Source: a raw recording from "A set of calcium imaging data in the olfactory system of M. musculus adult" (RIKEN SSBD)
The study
The authors use in vivo two-photon GCaMP imaging at several levels of the adult mouse olfactory system, from sensory neurons to mitral/tufted (M/T) cells, to compare activity during nasal airflow and during odors at several dilutions.

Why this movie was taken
It is one of many recordings in an odor series. The mouse is living and tracheotomized, with artificial sniffing (one cycle per 0.6 s, inferred). GCaMP3 reports calcium in olfactory bulb M/T cells (dendrites in glomeruli, inferred). The odor is valeraldehyde 1:100 (inferred from the file label), given for 12 s. Its timing was not recorded; onset at about 55 s is inferred from sampled trials of the series, so offset would be near 67 s. Both panels show the same 290 x 24 µm strip, 0.66 µm per pixel. Top: fluorescence (gray). Bottom: dF/F against the 48-53 s mean; black no change, red +30%, yellow +80%, white +150% or more, blue -25%, cyan -50%. It is blurred by 4 µm, without detector offset subtraction. The 252 frames, 0.111 s apart, each average 3 scans and cover 48.0-75.8 s of an 81 s recording. Motion and bleaching are uncorrected. No structures are labelled.

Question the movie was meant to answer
Does calcium in this strip change around the odor exposure or with the sniff cycle, and if so when, where and in which direction?

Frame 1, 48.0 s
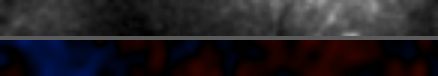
Mitral and tufted cells carry the olfactory bulb's output. Each normally sends one apical dendrite into a glomerulus, where its tuft collects glutamate from sensory axons that share one odorant receptor, while periglomerular and short-axon cells shape or suppress that drive. GCaMP3 reports calcium entering these dendrites through voltage-gated channels and NMDA receptors, so it follows spiking and synaptic input with a lag of some hundreds of milliseconds. Because sensory neurons can also respond to airflow pressure, artificial sniffing alone may drive calcium in some glomeruli at each 0.6 s cycle. Valeraldehyde, expected near 55 s, will test which tufts are excited, inhibited or left alone.

The strip is now at rest under clean airflow. One neuropil patch has high resting fluorescence, with bright streaks that are probably dendrites and one very bright spot, perhaps a process or cell body; a dim zone separates it from a weaker patch toward the other end. These are probably two glomeruli, though no borders are labelled. Calcium sits slightly above the baseline mean in the bright patch and modestly below it in the weaker one. That contrast could reflect different sniff phases, spontaneous activity, small tissue motion or noise, and one frame cannot separate them.

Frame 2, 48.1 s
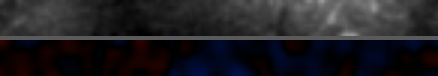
The M/T tufts of the two patches are changing in opposite directions, by amounts a little larger than noise. Averaged over each patch, the weaker one climbs within 0.11 s from about 3% below its baseline mean to about 1% above, while the bright patch slips from about 3% above to 1% below; noise moves a patch average by only about 1.3%. The dendrite-like streaks and very bright spot keep their resting pattern.

The speed does not rule out calcium. In vitro at 37 °C, GCaMP3 loses half its signal in roughly 0.13 s (inferred from PMC4630588), so it can follow a change of a few percent over one frame. If clean airflow excites the sensory axons, the two sets of tufts may be at different phases of one sniff, with the bright patch past its peak and the weaker one rising. One step cannot show this, and slight tissue movement remains possible. A sniff-driven signal would have to recur every 0.6 s, about every five to six frames.

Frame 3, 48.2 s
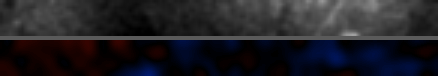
The weaker patch may be in the rising phase of a small calcium signal, though it is too early to call it an event. Its GCaMP3 signal has gone from modestly below its baseline mean, to about baseline, to slightly above it across much of the patch, all within 0.22 s. A steady drift in one direction fits calcium entering tufts during one phase of the 0.6 s sniff better than pure frame-to-frame noise does, but slow tissue movement could look the same. If airflow is the cause, the patch should fall and rise again over the next five or six frames.

The bright patch stays slightly below its mean, with its dendrite-like streaks and very bright spot still in place. So the contrast between patches has now reversed since the start, which agrees with it not being a fixed difference. The dip in the dim zone carries little weight, because few photons there make dF/F noisy.

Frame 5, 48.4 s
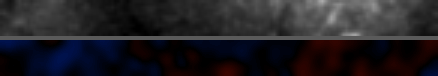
The bright patch's M/T tufts have turned upward again, which begins to look like one cycle of a small airflow-driven calcium signal. Their patch average fell smoothly from about 3% above its baseline mean at 48.0 s to about 4% below at 48.3 s, then rises to about 2% above in the last frame. Independent photon noise would not be expected to trace such a curve. The weaker patch peaked near +2% at 48.2 s and is now about 3% below its mean, so its crest came about two frames after the bright patch's, as if the same sniff reached its tufts later or drove them at another phase.

The fall in the weaker patch within 0.11 s is steep but small, so noise probably adds to it. The dendrite-like streak also looks shorter and more compact than before. Sideways pulsation of the tissue is only about 0.2 µm, enough to alter the bright patch by less than 1%, but a slight focus change cannot be excluded. The decisive test is whether the rise returns with each 0.6 s cycle.

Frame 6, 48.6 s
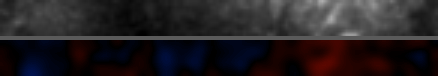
The bright patch's M/T tufts may be gaining a little calcium, since their GCaMP3 signal is above the baseline mean for a second frame and is now stronger, mostly around the dendrite-like streak. The rise is still well below +30%, but the fluorescence also looks brighter across much of that neuropil. Two rising frames fit calcium building up better than independent photon noise does.

The timing is also suggestive. This patch was slightly above its mean at 48.0 s, dipped, and is up again about 0.56 s later, close to one 0.6 s sniff. Airflow-driven glutamate release from sensory axons could produce that, but one return does not establish a rhythm. The streak looks longer again, so tissue moving in and out of the focal plane remains a good alternative.

The weaker patch shows no coherent response: its dip has broken into small areas above and below baseline, as expected from noise.

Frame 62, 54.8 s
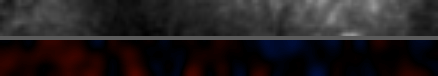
The bright patch's M/T tufts take up a little calcium with each clean-air sniff, before any odor arrives. Since 48.6 s, the patch has kept rising and falling about every 0.6 s by roughly 3.5% either side of its mean, completing about eleven cycles since 48.0 s, with the largest swings along the dendrite-like streak. The latest cycle runs from about 3% below baseline at 54.2-54.3 s to about 4% above at 54.5 s and back to baseline by 54.8 s. The weaker patch follows the same period at about 2%, crests about 0.15 s later and is near +3% at 54.6-54.8 s, while the dim zone changes by less than 1%. The same rhythm and order recur in three other trials of this field.

Airflow probably drives this by exciting pressure-sensitive sensory axons, as reported for respiration-locked activity in the bulb (PMC8007577), and mitral and tufted cells follow baseline sniffs in other anesthetized mice (PMC7378796). The lag suggests that the two glomeruli prefer different phases of the sniff. Sideways tissue movement predicts a change of only about 0.4%. Movement in depth cannot be measured here, but it would not readily give neighbouring patches a quarter-cycle offset. No valeraldehyde response has begun.

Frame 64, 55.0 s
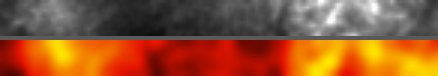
The M/T tufts in both patches are now taking in calcium rapidly, most likely because the first valeraldehyde-laden sniff has driven sensory axons to release glutamate. That input would depolarize the dendrites and open NMDA receptors and voltage-gated calcium channels. The weaker patch leads, reaching roughly +30 to +40% at 54.9 s while most of the bright patch is still below +30%; one frame later both are at about +40 to +80%. The lead may reflect differences in receptor affinity or in local inhibition, but one onset cannot tell.

This far exceeds the earlier fluctuations, and the dendrite-like streaks brighten in place, so tissue movement is a poor explanation. The timing also matches the inferred odor onset. The very bright spot changes much less than the neuropil around it, so it may be a structure that responds weakly. The dim zone rises more modestly, to about +20 to +30%, either from its own processes or from out-of-focus light. No region shows suppression.

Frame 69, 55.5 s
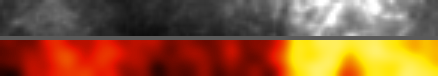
The M/T tufts of both patches are responding to a second odor-laden sniff, but the bright patch kept much more calcium in between. There GCaMP3 peaks near +80% on average at 55.1-55.2 s, sags to about +57% at 55.4 s, then jumps to about +90% at 55.5 s. This rise comes about half a second after the first, as expected if the next artificial sniff delivers more valeraldehyde before calcium has cleared.

The weaker patch drops further, from about +50% at 55.0-55.1 s to +19% at 55.4 s, and has climbed back only to about +29%. It retained about two fifths of its first response against about two thirds in the bright patch. Its axons may release glutamate more briefly, or local inhibition may end the tufts' response sooner; one cycle cannot decide.

A wedge beside the streak rises least, near +50% in its lower part. It covers a rounded, dimmer area and the very bright spot at the strip edge, whose high resting fluorescence changes little. The other bright spot rises with its neuropil, so the wedge probably holds fewer strongly driven dendrites.

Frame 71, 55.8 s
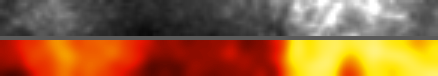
The weaker patch's M/T tufts continue to take in calcium, so the second sniff with odor has reached them too. Their GCaMP3 signal climbs from about +29% to +45% within one frame, then holds at 55.8 s. The peak comes 0.6 to 0.7 s after the one at 55.0 s, close to one sniff cycle, and most of the dim zone stays near +15 to +20%, which argues against a general brightness change.

The bright patch crests at about +100% at 55.6 s and eases to about +90%, so new calcium is probably adding to what has not yet cleared or been reported as cleared by GCaMP3. Here the bright patch rises first, reversing the order at onset, so the weaker patch's lead belongs to the first odor sniff rather than to every sniff. The first lead may reflect a lower threshold or faster odor arrival at its receptors, while the later order may reflect airflow phase or inhibition already engaged. The wedge beside the streak remains weakly responsive.

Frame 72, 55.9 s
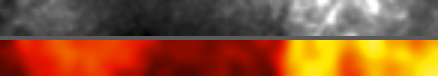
The M/T tufts of both patches are now between sniffs, with calcium falling as glutamate drive from the second odor-laden sniff wanes. The weaker patch drops from about +43% to +36%, and the bright patch from about +90% to +70% on average. The bright patch also sagged between its first and second rises, so this fits a sniff-linked cycle. If that is right, both patches should climb again near 56.1-56.4 s. Both stay far above baseline, as expected if calcium or GCaMP3 signal carries over from one sniff to the next.

The bright patch falls unevenly: the weakly responding wedge beside the streak now reaches across the strip at about +45 to +55%. Its dendrites may clear calcium sooner or receive less input. A fall of 20 points across the patch is too large for noise, and the dim zone slips by only about 2 points, so falling calcium explains most of it.

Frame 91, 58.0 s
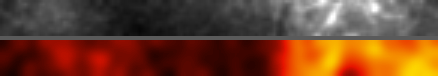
The M/T tufts are still being driven sniff by sniff, about 3 s into the odor, but each cycle now rides on a lower calcium level. The bright patch peaks near +66% on average at 57.4-57.5 s, falls to about +33% by 57.7-57.9 s, and climbs to about +54% at 58.0 s, which fits the next 0.6 s sniff. Its trough at 55.4 s was about +57%, so less signal now carries over between sniffs. Its successive peaks have declined steadily, from about +101% to +88%, +77% and +66%.

The weaker patch nearly keeps the same phase but lost its strength sooner: its peak fell from +45% to +31% by the third sniff and has stayed near +30%, with troughs near +10%. Sensory neurons probably adapt; after longer odor exposure, glomerular habituation has been traced mainly to the periphery (PMC4585128). Presynaptic inhibition, which limits glutamate release onto these tufts (PMC8578712), may contribute, with a different time course in each glomerulus.

The wedge beside the streak stays weakest but rises and falls with its neighbours, so it is not silent. The fall over about 0.2 s is fast but compatible with GCaMP3, so movement need not be invoked for the swings.

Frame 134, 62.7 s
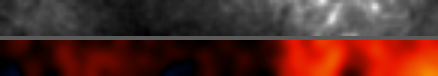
The M/T tufts are still following individual sniffs nearly 8 s after the inferred odor onset, but the bright patch now holds less sustained calcium. Its GCaMP3 peak averages about +45% at 62.3 s, against +66% around 57.5 s, and its trough about +16% rather than +33%. It is already climbing again at 62.7 s, near +30%, while the weaker patch stays near its trough, so the bright patch still leads, as it did at 55.6 s. Averaged over the odor-driven cycles the lead is only about 0.04 s.

The weaker patch has nearly stabilized, peaking near +23 to +27% and falling to about +8%, so most of the decline since 57.5 s is in the bright patch. Receptor adaptation and presynaptic inhibition remain likely causes, and bleaching should contribute little because one patch declines so much more than the other. The dim zone is back near baseline; its scattered dips flicker and do not show suppression. The streak dims at the trough and brightens at the peak in step with its neuropil, as dendrites losing and regaining calcium would.

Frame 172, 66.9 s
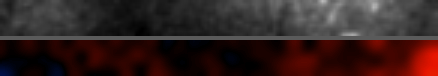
The M/T tufts keep following individual sniffs almost 12 s after the inferred odor onset, and their adaptation has slowed greatly. The bright patch peaks near +37% on average at 66.4-66.5 s, a little below its +45% at 62.3 s, while the weaker patch is unchanged near +25%. Receptor adaptation and presynaptic inhibition have probably come close to a balance with odor drive.

The fall now goes deeper: by 66.9 s the bright patch averages about +8%, below its recent troughs of +14 to +16%, and the weaker patch about +3%. At 62.7 s the bright patch was climbing again some 0.4 s after its peak, whereas here it is still falling. Odor may be leaving the airway, near the inferred 67 s offset, but a slightly late sniff would look the same.

Processes at the strip's far end respond most, near +56% on average and up to about +70%, and still hold about +23%. They have kept higher troughs than the bright patch throughout the later odor, near +35%, and crest about 0.04 s after it. A separate glomerulus with more sustained input would fit both features, though slower calcium clearance is also possible.

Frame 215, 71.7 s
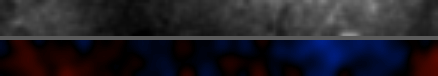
The M/T tufts have stopped responding to valeraldehyde, and the bright patch has lost calcium signal below its pre-odor level together with most of its response to clean airflow. The last odor-driven peak was at 66.4-66.5 s, and the next one, due near 67.1 s, never came. Since about 68 s the bright patch has averaged 5 to 6% below baseline, about 10% along the streak. Its swing with each sniff, about 3.5% before odor, nearly vanished at 68-70 s and is still below 1% at 70-72 s. The weaker patch keeps swinging by about 2%, around a mean that has returned from slightly below baseline to about baseline.

Other trials of this field show the same undershoot and loss of rhythm, and resting fluorescence is back at the start of each trial. The very bright edge spot has not dimmed, so bleaching is a poor explanation. Adapted sensory axons, lingering inhibition or reduced transmitter release after strong drive would lower both resting calcium and airflow-driven calcium. A small local focus change could still add to the dip.

The far-end processes settle about 4 to 5% above baseline, so slow clearance or a shifted baseline remains possible there.

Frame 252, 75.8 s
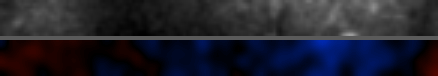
The M/T tufts remain without an odor response about 9 s after the inferred offset, and the bright patch is only partly recovering from its post-odor depression. Its average has crept up from 5 to 6% below baseline to about 4% below, about 6% along the streak. Its swing with each sniff has returned to about 2%, still short of the 3.5% before odor. The last cycle dips near 75.2 s, lifts at 75.5 s and dips again at 75.8 s, about 0.6 s apart. The weaker patch still swings by about 2% around a mean slightly above baseline, later in the cycle than the bright patch, as before odor.

Rhythm and resting signal recovering together fit adapted sensory axons or lingering inhibition gradually releasing the tufts. Because the weaker patch has not sunk, uniform bleaching does not explain the undershoot, and other trials of this field also show the rhythm fail and return. A lasting local focus shift could still account for part of the lower resting level.

Overall, clean airflow drove small calcium cycles in both patches, and valeraldehyde greatly enlarged them, with peaks at each sniff that shrank through probable adaptation or presynaptic inhibition. No suppression during odor was convincing.

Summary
Mitral/tufted tufts receive glutamate from sensory axons in each glomerulus, and GCaMP3 reports the resulting calcium entry. From 48.0 to 54.8 s, under clean airflow, two patches, probably separate glomeruli, showed small calcium cycles every 0.6 s: about 3.5% either side of the mean in the bright patch and 2% in the weaker one, which crested about 0.15 s later. Calcium rose abruptly in both at 54.9-55.0 s, as valeraldehyde presumably reached the epithelium. The bright patch crested near +100% at 55.6 s on the second odor sniff, while the weaker patch reached about +50% at first and +45% on the second. Calcium then rose and fell with each of about 20 sniffs, with smaller peaks and deeper troughs. The kymograph, taken near the strip's far end, shows this decline slowing after about 60 s, with cycles continuing until the last driven peak at 66.5 s and a fall near 67 s. Receptor adaptation and presynaptic inhibition probably reduced the drive. Afterwards the bright patch lay about 4 to 6% below baseline and its airflow rhythm almost disappeared before partly returning, while the weaker patch came back to about baseline and kept its rhythm.

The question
Yes, calcium changes with both the odor and the sniff cycle. During odor it increases in both patches, with the largest fluorescence change in the bright one; compare 48.0-48.6 s with 55.5 and 62.7 s. Percentages should be compared between patches with care, because the detector offset was not subtracted. The response lasts from about 54.9 to 67 s, which supports the inferred 12 s exposure. Calcium is modulated every 0.6 s during odor and also in clean air before it. Sideways tissue movement is too small to explain the clean-air rhythm, the patches differ in phase, and the same pattern recurs in three other trials; airflow-driven input is therefore likely, although movement in depth was not measured. No convincing suppression occurs during odor. Afterwards, resting signal and airflow modulation both fall in the bright patch (71.7 s) and partly recover (75.8 s).

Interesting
First, odor changes the relative timing of the two patches. In clean air the weaker one crests about 0.15 s after the bright one, but during odor only about 0.04 s after it, though it leads on the first odor sniff. Odor may advance its glomerular input relative to airflow drive. The timing is fairly certain, its cause is not. Faster imaging of axons and tufts with recorded nasal pressure would test this.

Second, the weaker patch loses much of its response by the third sniff and then stabilizes, while the bright patch declines for longer. Glomeruli may differ in receptor adaptation or presynaptic inhibition. Confidence in the time courses is good because other trials agree. Imaging axons and tufts together, with GABA-B blockade and repeated trials, could separate these causes.

Third, the bright patch's undershoot comes with a nearly lost airflow rhythm that returns over about 8 s. Adapted sensory axons or lingering inhibition could lower both. Bleaching is unlikely because resting fluorescence is restored between trials, but a focus shift could contribute to the lower resting level. A calcium-insensitive reference fluorophore, longer recordings and blank trials would distinguish them.

